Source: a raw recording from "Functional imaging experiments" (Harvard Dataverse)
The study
Two-photon imaging of one mushroom body output neuron type (MBON03, MBON04 or MBON22) in 27 tethered Drosophila, each recorded in five 5-min trials: alone, before, during, and 1 h and 2 h after a second fly enters. The alone trial is the control.

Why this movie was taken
It is trial 3 of 5 for one head-fixed adult female on an air-supported ball (group-housed, inferred from the label "gro"), with the second fly just let into the arena. Neurites of MBON03 (MBON-beta'2mp) express GCaMP6s and tdTomato. Three panels show one field: top, green, GCaMP6s (calcium); middle, GCaMP6s dF/F, black (0 or less) through purple and orange to pale yellow (2 or more), F0 being each pixel's 20th percentile in this movie, with dim pixels damped; bottom, magenta, tdTomato, a calcium-insensitive structural marker. Single plane, 0.311 µm/pixel, orientation unknown; 300 frames 1.00 s apart (0 to 300.6 s), each the mean of 8 raw frames. Aligned on tdTomato and smoothed; edges filled by reflection. No timed stimulus; walking and encounters are not shown. Focal drift, deformation and bleaching are uncorrected, so changes shared with tdTomato may not be calcium. The authors excluded the first minute because laser onset appeared to affect fluorescence.

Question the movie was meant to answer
Does MBON03 calcium change over the trial while a second fly is in the arena, and if so, when and in which neurites, independently of tdTomato?

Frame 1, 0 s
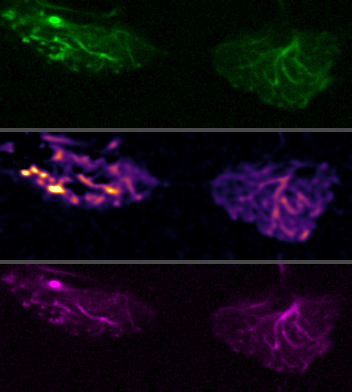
MBON03, a mushroom body output neuron, carries the lobes' learned and innate valence signals onward. From other work, its dendrites in the β'2m and β'2p compartments collect Kenyon cell input that local dopamine neurons can reweight. Each cell's dendrites lie in the hemisphere opposite its cell body, and its glutamatergic axon targets neuropils outside the lobes, mostly on the dendrites' side [PMC4273437]. Calcium entering through synaptic receptors and voltage-gated channels brightens GCaMP6s over roughly a second, so this movie can follow slow activity while another fly is present, but not single spikes.

Two separate arbors are in the plane, probably one from each hemisphere. One fans out from a stout trunk into fine branches, as a dendritic tree would. The other combines a long branch with a string of beads that look like presynaptic varicosities, though one plane cannot assign them. An intense spot, bright in tdTomato too, probably reflects a thick neurite in section rather than activity.

Calcium appears raised across both arbors relative to their low level in this movie, moderately in the fan's fine neuropil and in the distal part of the other arbor. The beads reach the top of the dF/F scale, but their tdTomato is also more than twice its usual level in this movie, so most of that peak is structure lying in the plane rather than presynaptic calcium. Laser onset or bleaching could contribute to the rest. One frame cannot tie it to the second fly.

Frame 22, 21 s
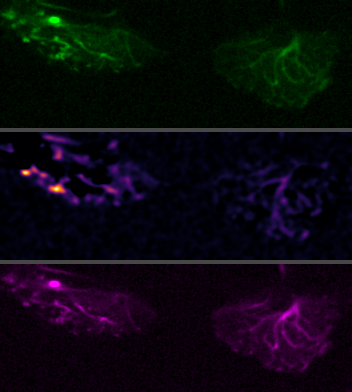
MBON03 calcium falls in both arbors over most of these 21 s. GCaMP6s first brightens a little further, by about 17% relative to tdTomato in the fan at 1 s, then declines from there. A second, smaller lift fills the fan's fine neuropil at 14 to 17 s before dF/F drops to near baseline except along the trunk and main branches. By 21 s the fan's GCaMP6s, relative to tdTomato, has lost about 40% of its peak and the other arbor's distal part about a third. TdTomato falls only about 10% in the fan and slightly more in the other arbor, so lost structure explains little of the change.

GCaMP6s usually clears within seconds, so this slower decline probably tracks waning sustained drive, perhaps from Kenyon cells. If the arbors belong to the two hemispheres, the parallel fall suggests shared input or brain state. Recovery from laser onset fits as well: this is the excluded first minute, and a similar fall opens the same fly's alone trial, so a second fly is not needed to produce it.

The beads still stand out, but their dF/F drops and returns along with shifts in which neurites are sharp in tdTomato. Their near-maximal signal is therefore mostly focal, with only a modest calcium decline beneath it. The plane also shifts at 14 to 17 s, so the fan's second lift may be partly focal.

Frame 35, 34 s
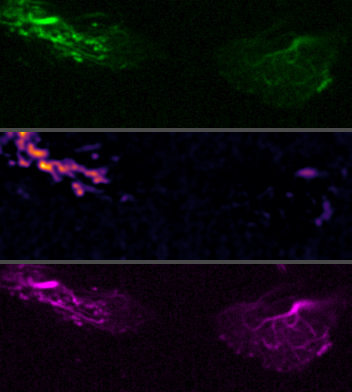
MBON03 calcium keeps settling until about 30 s. The plane is stable over those seconds, and the fan's remaining GCaMP6s elevation along its trunk and branches fades nearly to baseline while its tdTomato holds. The other arbor's beads decline less. This extends the slow fall seen earlier, still within the laser-onset period.

Between 30 and 34 s the brain moves and the plane cuts different neurites, perhaps because the fly moved. In tdTomato, the fan's trunk now turns sideways and its branches rearrange, while the intense spot stretches into a rod, as expected of a thick neurite cut obliquely. The new dF/F patches on the fan's trunk and margin match these structures, so they are probably not calcium.

The beaded arbor brightens sharply, mostly between 33 and 34 s, but tdTomato in the same beads rises by the same factor, about 1.7-fold in that second. Neurites entering the plane therefore explain this surge, and calcium entry is not needed. The fan's fine neuropil stays low as well, so the neuron as a whole is quiet through this movement.

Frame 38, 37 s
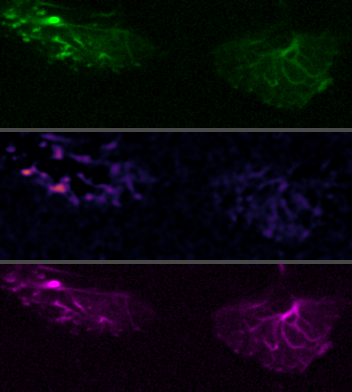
MBON03's sharp brightening in the beaded arbor does not persist. Most of its dF/F is lost between 34 and 35 s, as the intense tdTomato rod shortens back toward a spot and the neurites around it change. GCaMP6s usually takes longer than that to clear, so the plane leaving those neurites explains most of the drop, and the earlier surge was probably largely focal too. By 37 s a different set of beads and a thin distal branch stand out, and tdTomato shows that new set as well.

The fan behaves differently. It is near baseline at 35 s, then a weak, diffuse GCaMP6s rise appears at 36 s and spreads through its fine branches by 37 s, with a similar faint rise in the distal part of the other arbor. The fan's tdTomato sharpens along some branches but does not brighten comparably overall. This could be a small calcium rise from distributed Kenyon cell input, but the plane is still moving, so it needs to persist to count.

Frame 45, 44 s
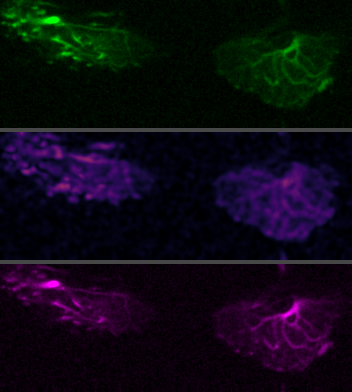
MBON03 calcium now rises in both arbors. The fan's faint GCaMP6s rise from 37 s strengthens to 39 s, dips slightly at 40 s and climbs slowly again to 44 s, ending about 20% higher relative to tdTomato than at 37 s. The distal part of the other arbor gains a similar amount. At 44 s the raised signal looks like a sudden step, because the fan's fine neuropil and much of the other arbor fill in evenly, but the increase over the preceding second is small. TdTomato stays nearly steady in the fan. Distributed Kenyon cell input or a brain-state change reaching both sides could produce this gradual build-up.

The even look at 44 s is probably partly focal: tdTomato shows the fan's trunk turning sideways and the intense spot stretching. The beads also brighten in GCaMP6s to about 40 s, by roughly a quarter, but tdTomato in them brightens almost as much, and they lose their peaks in the shift at 44 s. Their large dF/F changes therefore follow the plane, exaggerated because their F0 was set by planes that usually miss them. A link to the second fly cannot be tested here, and this is still the excluded first minute.

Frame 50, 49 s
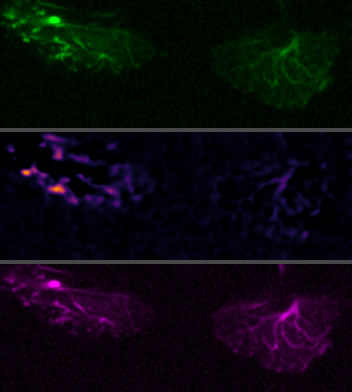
MBON03 probably completes a brief calcium transient shared by both arbors. The moderate GCaMP6s signal across the fan and the distal part of the other arbor at 44 s weakens slightly by 45 s, then fades nearly to baseline in the fan by 47 to 48 s, a pace that fits GCaMP6s clearing after input wanes. The fan's tdTomato holds. At 48 s the trunk and the stretched thick neurite look much as they did at 44 s, yet dF/F is far lower in both arbors. This similar plane means that most of the raised signal at 44 s was calcium. Common Kenyon cell drive or a brain-state change could be the source.

The beads instead peak at 46 to 47 s as the tdTomato rod lengthens, then dim as it shortens, so their change is probably largely focal. At 49 s the plane shifts again: new beads stand out beside neurites below baseline, and the fan's trunk straightens without renewed diffuse calcium.

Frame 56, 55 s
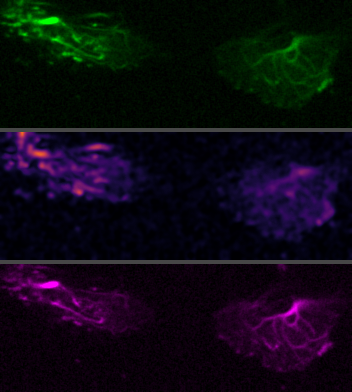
MBON03 probably begins a second calcium rise shared by both arbors. The neuron stays quiet through 51 s, with the fan near baseline and the plane steady. A faint, diffuse GCaMP6s rise then fills the fan's fine neuropil at 52 s, strengthens at 53 s, holds at 54 s and steps up at 55 s, with a parallel rise in the distal part of the other arbor. The fan's diffuse tdTomato does not brighten to match, which favors calcium.

The plane shifts from 52 s, as the thick neurite stretches into a rod and the fan's trunk turns sideways. The local peaks on the trunk, marginal patch, rod and beads are therefore probably partly focal; the beads that stood out at 49 s give way to others.

As at 44 s, the rise accompanies brain motion. Movement-related input or arousal reaching both arbors could explain both, but behavior is not shown, and this is still the excluded first minute.

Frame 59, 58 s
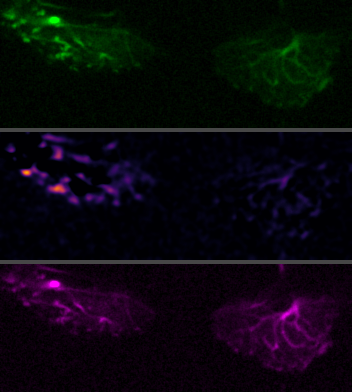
MBON03's second shared calcium rise proves brief. It peaks near 55 s, and GCaMP6s then dims in both arbors at 56 s while the thick neurite and the fan's trunk keep almost the same tdTomato shape, so that first step down is probably calcium clearing as drive wanes. The fan's fine neuropil loses most of its remaining dF/F at 57 s and is near baseline by 58 s, although its diffuse tdTomato holds.

The plane shifts over those last two seconds: the rod shortens to a spot and the fan's branches rearrange. The faint dF/F along the fan's trunk and branches, and the beads that brighten beside neurites falling below baseline, are therefore probably focal. The other arbor's distal part keeps a weak signal, but tdTomato changes there too.

The peaks at 44 and 55 s both accompany brain motion and fade within seconds. Movement- or arousal-linked input could explain that, but the brain moved as much at 34 s without any rise in the fan, so motion and calcium are only loosely tied, and behavior is not shown.

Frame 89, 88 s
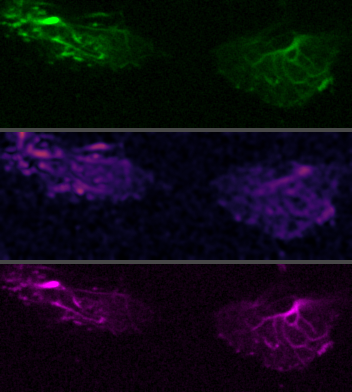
MBON03 quiets until about 80 s, then calcium rises in both arbors, for the first time outside the excluded first minute. The fan keeps a weak GCaMP6s signal to about 64 s, sinks to its lowest level of the trial so far near 75 to 80 s, and begins to brighten at 81 s. The rise is faint and diffuse at 83 s; by 88 s moderate dF/F fills the fine neuropil and much of the other arbor, and the fan's GCaMP6s relative to tdTomato has gained about 60%. At 78 and 88 s the fan's trunk and the stretched thick neurite look similar in tdTomato, so focus alone cannot explain most of this rise. Common Kenyon cell drive or a brain-state change, building over several seconds, could.

The beads alternate between two sets as the thick neurite switches between spot and rod, confirming focal selection. Within each set they weaken, at 73 versus 63 s and 78 versus 68 s, and relative to tdTomato they dip and recover along with the fan by a smaller amount, so a modest calcium change probably underlies them too.

The rod-like plane at 68 and 78 s brings no fan rise, so brain motion alone does not raise the signal.

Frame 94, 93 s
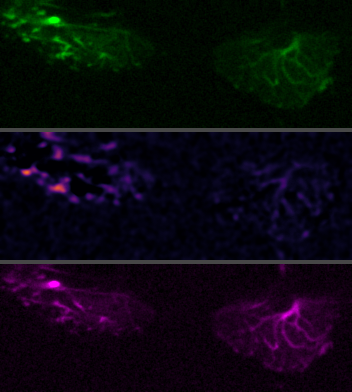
MBON03's third calcium rise ends here, and its decay strengthens the case that it was calcium. From 88 to 90 s the fan's trunk and the stretched thick neurite hold a similar tdTomato shape, yet diffuse dF/F starts draining from the fan's fine neuropil, which is near baseline by 92 s. GCaMP6s relative to tdTomato falls about 20% in the fan over these four seconds, a decline that fits GCaMP6s clearing as common drive wanes. The other arbor's distal part falls by only about half as much and keeps a weak signal at 92 and 93 s.

The fan's trunk and the other arbor's beads look raised for longer, to 90 s, but their tdTomato is high over the same seconds. Once that is allowed for, both decline together with the fine neuropil, so there is no sign that thick processes or beads clear calcium later.

At 93 s the thick neurite becomes a compact spot and the fan's branches rearrange. The beads now bright beside neurites below baseline are therefore probably focal, as before, while the fan stays quiet.

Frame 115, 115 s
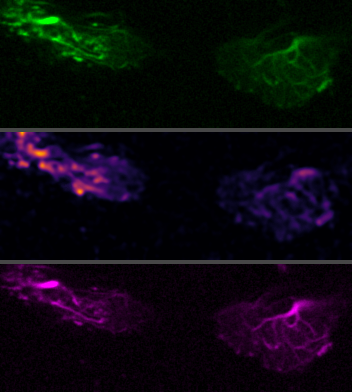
MBON03 keeps producing modest calcium rises instead of settling. GCaMP6s rises diffusely through the fan and the other arbor's distal part near 96 to 97 s and falls to a low in the fan at 101 s. It then steps up at 102 s and stays raised to 115 s, with shallow dips near 109 and 112 s. This is a plateau of some 13 s carrying small ripples, which suggests sustained drive or transients repeated too quickly to clear.

The fan's tdTomato is similar at 93, 101, 108 and 111 s, with the thick neurite a compact spot, yet dF/F in the fan is lowest at 101 s and clearly higher by 108 and 111 s. That favors calcium, probably from common Kenyon cell drive or brain state. The same beads also dip at 101 s and recover at 108 s, by more than their tdTomato changes, so they probably carry some calcium change too.

At 115 s the neurite stretches and the trunk turns sideways, so the sharp peaks on the trunk and new beads are probably mostly focal. The other arbor's distal part follows the fan through the low at 101 s and the recovery at 108 to 111 s, and both are highest near 114 to 115 s, which supports a shared input.

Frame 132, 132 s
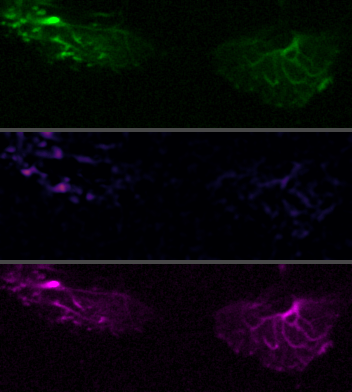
MBON03 lets the raised calcium of the previous interval fall, then probably produces one more brief rise, clearest in the fan. By 121 s GCaMP6s in the fan is near baseline, with only a fading diffuse signal in the other arbor's distal part. At 123 s dF/F fills the fan's fine neuropil again, and it is largely gone by 126 s. The fan's tdTomato looks alike at 121, 123 and 132 s, yet dF/F is high only at 123 s, which favors a short burst of Kenyon cell drive over focus. The other arbor responds weakly, so the drive may be unequal or that plane less sensitive.

The rod-like plane of 115 s returns at 126 and 129 s, now without diffuse signal in either arbor, so the 115 s rise there was mostly calcium. The trunk patch and beads return almost as strong, confirming that their peaks are largely focal, though persistent local bead calcium cannot be excluded. By 132 s both arbors are quiet.

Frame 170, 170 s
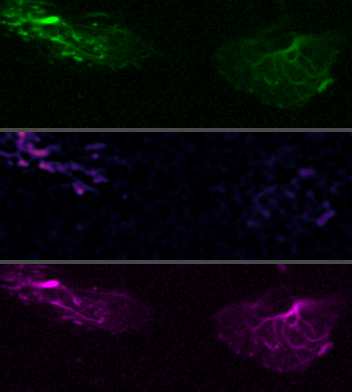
MBON03 sinks into its longest and deepest quiet stretch so far, then recovers abruptly. From 132 s GCaMP6s in the fan's fine neuropil declines steadily, falling by about 30% relative to tdTomato to its low at 165 to 167 s, and the other arbor's distal part falls with it by about half as much. Much of this stretch lies at or below F0, so dF/F shows only black and hides the slope. Shared Kenyon cell drive probably wanes, or inhibition deepens; steady bleaching is unlikely, because the signal comes back.

Between 167 and 169 s GCaMP6s jumps by about 45% in the fan and 20% in the distal part, while the fan's tdTomato does not rise to match. The step looks faint in dF/F because it starts from below baseline, and at 170 s it persists as a diffuse haze. Its speed and its appearance in both arbors favor renewed drive to the neuron over a change of plane.

The beads swing between strong and weak within seconds, bright near 137, 143, 151 and 163 s and dim near 138, 146, 160 and 165 to 167 s. Their tdTomato swings by nearly the same factor as the thick neurite lengthens and shortens, so this is repeated brain motion, not presynaptic calcium. Relative to tdTomato the beads change little during the long decline and rise about 10% with the fan's recovery.

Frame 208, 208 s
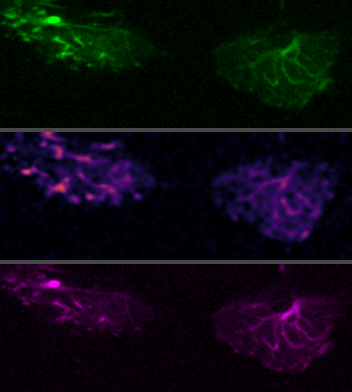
MBON03's partial recovery lapses, and two strong calcium rises in both arbors follow. GCaMP6s fades from 170 to 176 s, lifts weakly at 178 s and stays low from 180 to 188 s. It then climbs through the fan's fine neuropil to a peak at 192 s, about 50% above its 188 s level relative to tdTomato, with the other arbor's distal part peaking about a second later. From there it drains over some ten seconds, still visible in both arbors at 195 s and near baseline at 202 s. A second rise starts about 203 s and reaches the same height in the fan at 208 s, most of it gained in the last two seconds.

The tdTomato planes at 183, 195 and 208 s look alike, with the thick neurite a compact spot, yet diffuse dF/F climbs from near baseline to clearly raised. That favors calcium, probably from shared Kenyon cell drive or brain state, and shows bleaching has not erased responsiveness. The fast rise and slow fall at 192 s suggest a burst of input followed by gradually waning drive, since GCaMP6s alone would clear sooner.

The beads' near-maximal signal at 202 s accompanies the stretched thick neurite and sharper tdTomato, so it is largely focal. Between the matched planes at 195 and 208 s, beads and neurites brighten modestly beyond tdTomato, probably with some calcium.

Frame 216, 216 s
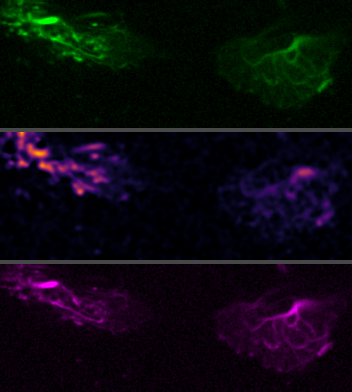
MBON03 holds its shared calcium rise for several seconds, then lets it fall. Diffuse GCaMP6s peaks near 209 to 210 s and stays moderate through the fan's fine neuropil and the other arbor's distal part to 213 s, even as the plane drifts, so Kenyon cell drive or a brain-state change was probably sustained, or repeated quickly enough for the transients to merge. By 215 s dF/F has dropped in both arbors, although the fan's trunk and thick neurite look much as they did at 213 s in tdTomato. That favors calcium clearing as drive wanes.

The beads peak at 209 s and weaken by 211 s while the fan stays raised, but tdTomato in the same beads falls by the same quarter. The drop is therefore a focal shift, and relative to tdTomato the beads stay raised along with the fan.

At 216 s the thick neurite stretches into a rod and the fan's trunk turns sideways, so the bright new beads, trunk patch and margin are largely focal. The fan's fine neuropil keeps a weak diffuse signal, still somewhat above its level before the rise, so the neuron has not yet returned to rest.

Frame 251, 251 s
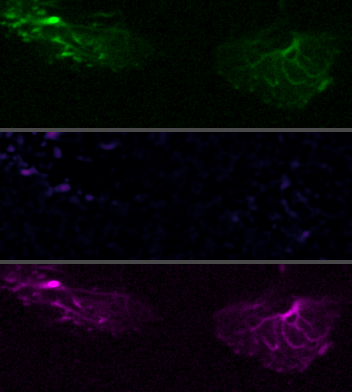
MBON03 produces two more calcium rises shared by both arbors, then falls quiet. GCaMP6s in the fan's fine neuropil is low near 220 s and weak at 222 s. It builds from 225 s to a peak at 228 s and subsides by 233 to 235 s. It builds again from 236 s to a peak at 240 s, the highest since the opening seconds, and is spent by 244 to 245 s. The other arbor's distal part follows both rises, fading more slowly after the first. By 245 s mainly the fan's trunk still stands out, and by 251 s both arbors sit near or below baseline. Each rise takes a few seconds to climb and a few to clear, which fits brief common Kenyon cell drive or a brain-state change.

The tdTomato planes support calcium: the thick neurite and trunk look similar at 233 and 239 s, and again at 228 and 251 s, yet diffuse dF/F differs strongly within each pair. The beads and trunk patch are strong at 222 and 245 s, when the neurite is rod-like and the fan is low, so those peaks are largely focal. At 239 to 240 s the beads rise by 10 to 20% beyond their tdTomato, so they probably share some of the calcium seen in the fan.

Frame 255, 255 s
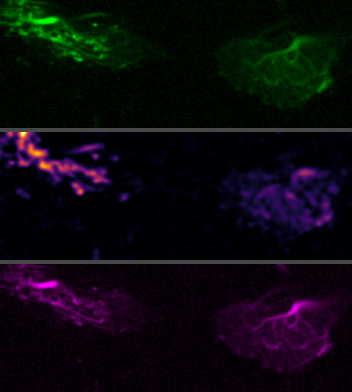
MBON03 begins another calcium rise, ending the quiet seen at 251 s. The fan stays near baseline through 252 s, then GCaMP6s rises faintly and diffusely at 253 s, before its trunk has clearly turned. The signal remains weak at 254 s and grows at 255 s to fill much of the fine neuropil, now about 40% above its 252 s level relative to tdTomato. The fan's diffuse tdTomato does not brighten to match, and the plane changes little between 254 and 255 s, which favors calcium entry from renewed Kenyon cell drive over focus.

The plane shifts mainly between 253 and 254 s, as the thick neurite lengthens and the fan's trunk turns sideways. The beads jump in dF/F at that step and about double by 255 s, but tdTomato in the same neurites rises almost as much, leaving only about a 10% gain that could be calcium.

The other arbor's distal neuropil looks nearly dark in dF/F because less of it lies in the plane, and its tdTomato dims. Relative to tdTomato its GCaMP6s climbs by about a third, mostly at 255 s, so the rise is probably shared by both arbors.

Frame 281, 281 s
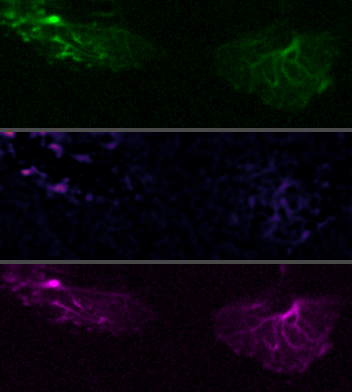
MBON03 produces one more calcium rise near 277 s, clearest in the fan. After 255 s, GCaMP6s in the fan weakens to about 261 s, stays modestly raised to 269 s, and is weak again by 271 to 275 s. It then brightens at 276 s and by 277 s moderate dF/F fills its fine neuropil and branches. The fan's trunk and the rod-like neurite look alike in tdTomato at 275 and 277 s, so focus explains little of this step, which probably reflects a brief burst of shared Kenyon cell drive.

The beads do not follow that timing. Their dF/F surges at 274 to 276 s, before and during the fan's rise, as the thick neurite lengthens and their tdTomato nearly doubles, and it is already dropping at 277 s. Most of that surge is therefore focal. Relative to tdTomato the beads gain only about 10% at 277 s, along with the fan, which fits a modest presynaptic rise if they are varicosities.

The other arbor's distal neuropil, faintly raised near 257 to 259 and 266 s, changes little at 277 s, so the response is uneven or that plane less sensitive.

By 281 s the fan is nearly quiet, fitting GCaMP6s clearance, and the thick neurite is a compact spot with different beads in view.

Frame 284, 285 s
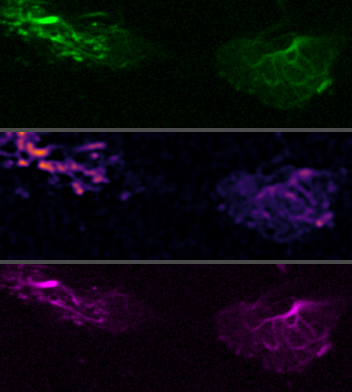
MBON03 begins another calcium rise, only a few seconds after the 277 s rise faded. GCaMP6s is nearly quiet in the fan at 281 s, spreads weakly along its branches by 283 s, then strengthens at 284 s and by 285 s fills more of the fine neuropil, about a quarter higher relative to tdTomato than at 281 s. The fan's diffuse tdTomato stays level, which favors calcium entry, perhaps from renewed Kenyon cell drive.

The beads climb more steeply, but the plane shifts with them: the thick neurite stretches from a spot toward a rod by 284 s, and tdTomato rises about 2.5-fold in the beaded neurites. Most of their surge, like the peaks on the fan's trunk and margin, is therefore focal, with about a tenth left over that could be calcium.

The other arbor's distal neuropil is raised at 283 and 284 s and looks darker at 285 s. As less of it lies in the plane, its GCaMP6s relative to tdTomato stays above the 281 s level, so this rise is probably shared by both arbors, if unequally.

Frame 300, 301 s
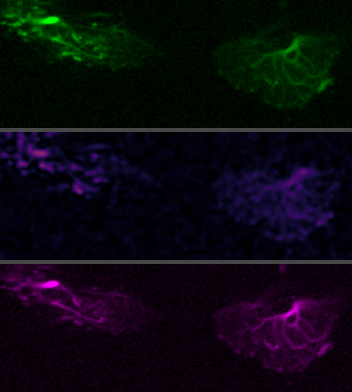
MBON03 keeps producing calcium rises to the end of the trial. The rise under way at 285 s peaks at 286 s, one of the strongest since the opening seconds, and the fan's GCaMP6s falls back by 290 s. It stays weak to 293 s, then grows to a second rise that is full by 296 s, holds to 299 s and is fading at 301 s. The fan's tdTomato does not brighten to match, so renewed Kenyon cell drive is the likeliest source. Near 290 s dF/F darkens even outside the arbors, but the fan's low remains once that background is allowed for. The other arbor's distal part, relative to tdTomato, stays raised from 286 to 296 s and does not share the dip at 290 s.

The beads are near maximal at 288 and 296 s, when the thick neurite is rod-like, and weak when it shortens, and their tdTomato swings with them, so these peaks are largely focal. They fade from 296 to 298 s as their tdTomato falls, while the fan holds steady, so this is no sign of a separate signal in the beads.

Across the trial, the fan gives the clearest evidence of recurrent, brief calcium rises beyond tdTomato changes. Linking them to the second fly needs encounter times, which are not shown.

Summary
MBON03 pools Kenyon cell input, which dopamine can reweight in other work, and carries valence signals out of the mushroom body lobes. Its calcium showed no single sustained response. Instead it produced recurrent rises, mostly lasting seconds. A high initial level fell by about 30 s, within the excluded laser-onset period; a similar fall opens the same fly's alone trial. Rises in the fan then peaked near 44, 55, 88 and 96 s, formed a plateau from 102 to 115 s, and briefly reappeared at 123 s. From about 132 s calcium sank to the lowest level of the trial at 165 to 167 s, then jumped partway back within 2 s. Stronger rises followed near 192, 208 to 213, 228, 240, 255, 277, 286 and 296 to 299 s. The other arbor's distal part followed most of them, suggesting common Kenyon cell drive or brain state. Meanwhile, brain motion repeatedly swapped which neurites lay in the plane, and the large bead and trunk-patch peaks followed that motion.

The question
Partly. MBON03 calcium very probably changes over the trial independently of tdTomato, in both arbors. After the first minute, the fan's GCaMP6s relative to tdTomato ranges from about 0.64 to 1.47 of its median, and the tdTomato image, which records the plane, predicts none of that. Similar planes agree: diffuse signal is far higher at 208 than at 183 s, at 277 than at 275 s, and at 255 than at 254 s. Planes at 115 and 216 s look alike, and calcium is about equal in them. Bead dF/F is the opposite case: tdTomato predicts about 96% of the variance in bead GCaMP6s. What is left over in the beads rises and falls with the fan (correlation near 0.87), but by less.

The movie does not show that the second fly caused any of this. The same fly has about as many fan rises when alone or with the other fly out of sight (13 and 12 beyond the first minute, against 11 here). What stands out here is the long low, about 32 s below 0.85 of the median, against at most 6 s in those two trials and 4 s in the trial an hour later. One fly and a shifting plane cannot tie that to company; encounter times are needed.

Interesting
First, the long low ends in an abrupt recovery in the fan, the distal part and the beads together. Waning Kenyon cell drive, inhibition or a pause in behavior could cause it. I am fairly confident of the event, not of its cause. Aligning it with ball rotation and fly distance, and asking whether other flies show such lows, would test this.

Second, the two arbors are usually coupled but sometimes differ: after 115 s the distal part fades more slowly, at 277 s the fan rises while the distal part barely changes, and near 290 s only the fan dips. If they belong to two hemispheres, input may be unequal. Confidence is low, because each plane cuts different neurites. Volumetric imaging with traced anatomy could decide.

Third, beads follow the fan with a smaller calcium change, least of all during the long low. If they are presynaptic, output calcium may be buffered against slow dendritic changes, or bright beads may simply respond less because of their sensor level or resting calcium. Confidence is low. Fast volumetric imaging with a synaptically targeted calcium sensor, plus a calcium-insensitive GFP control, would test this.

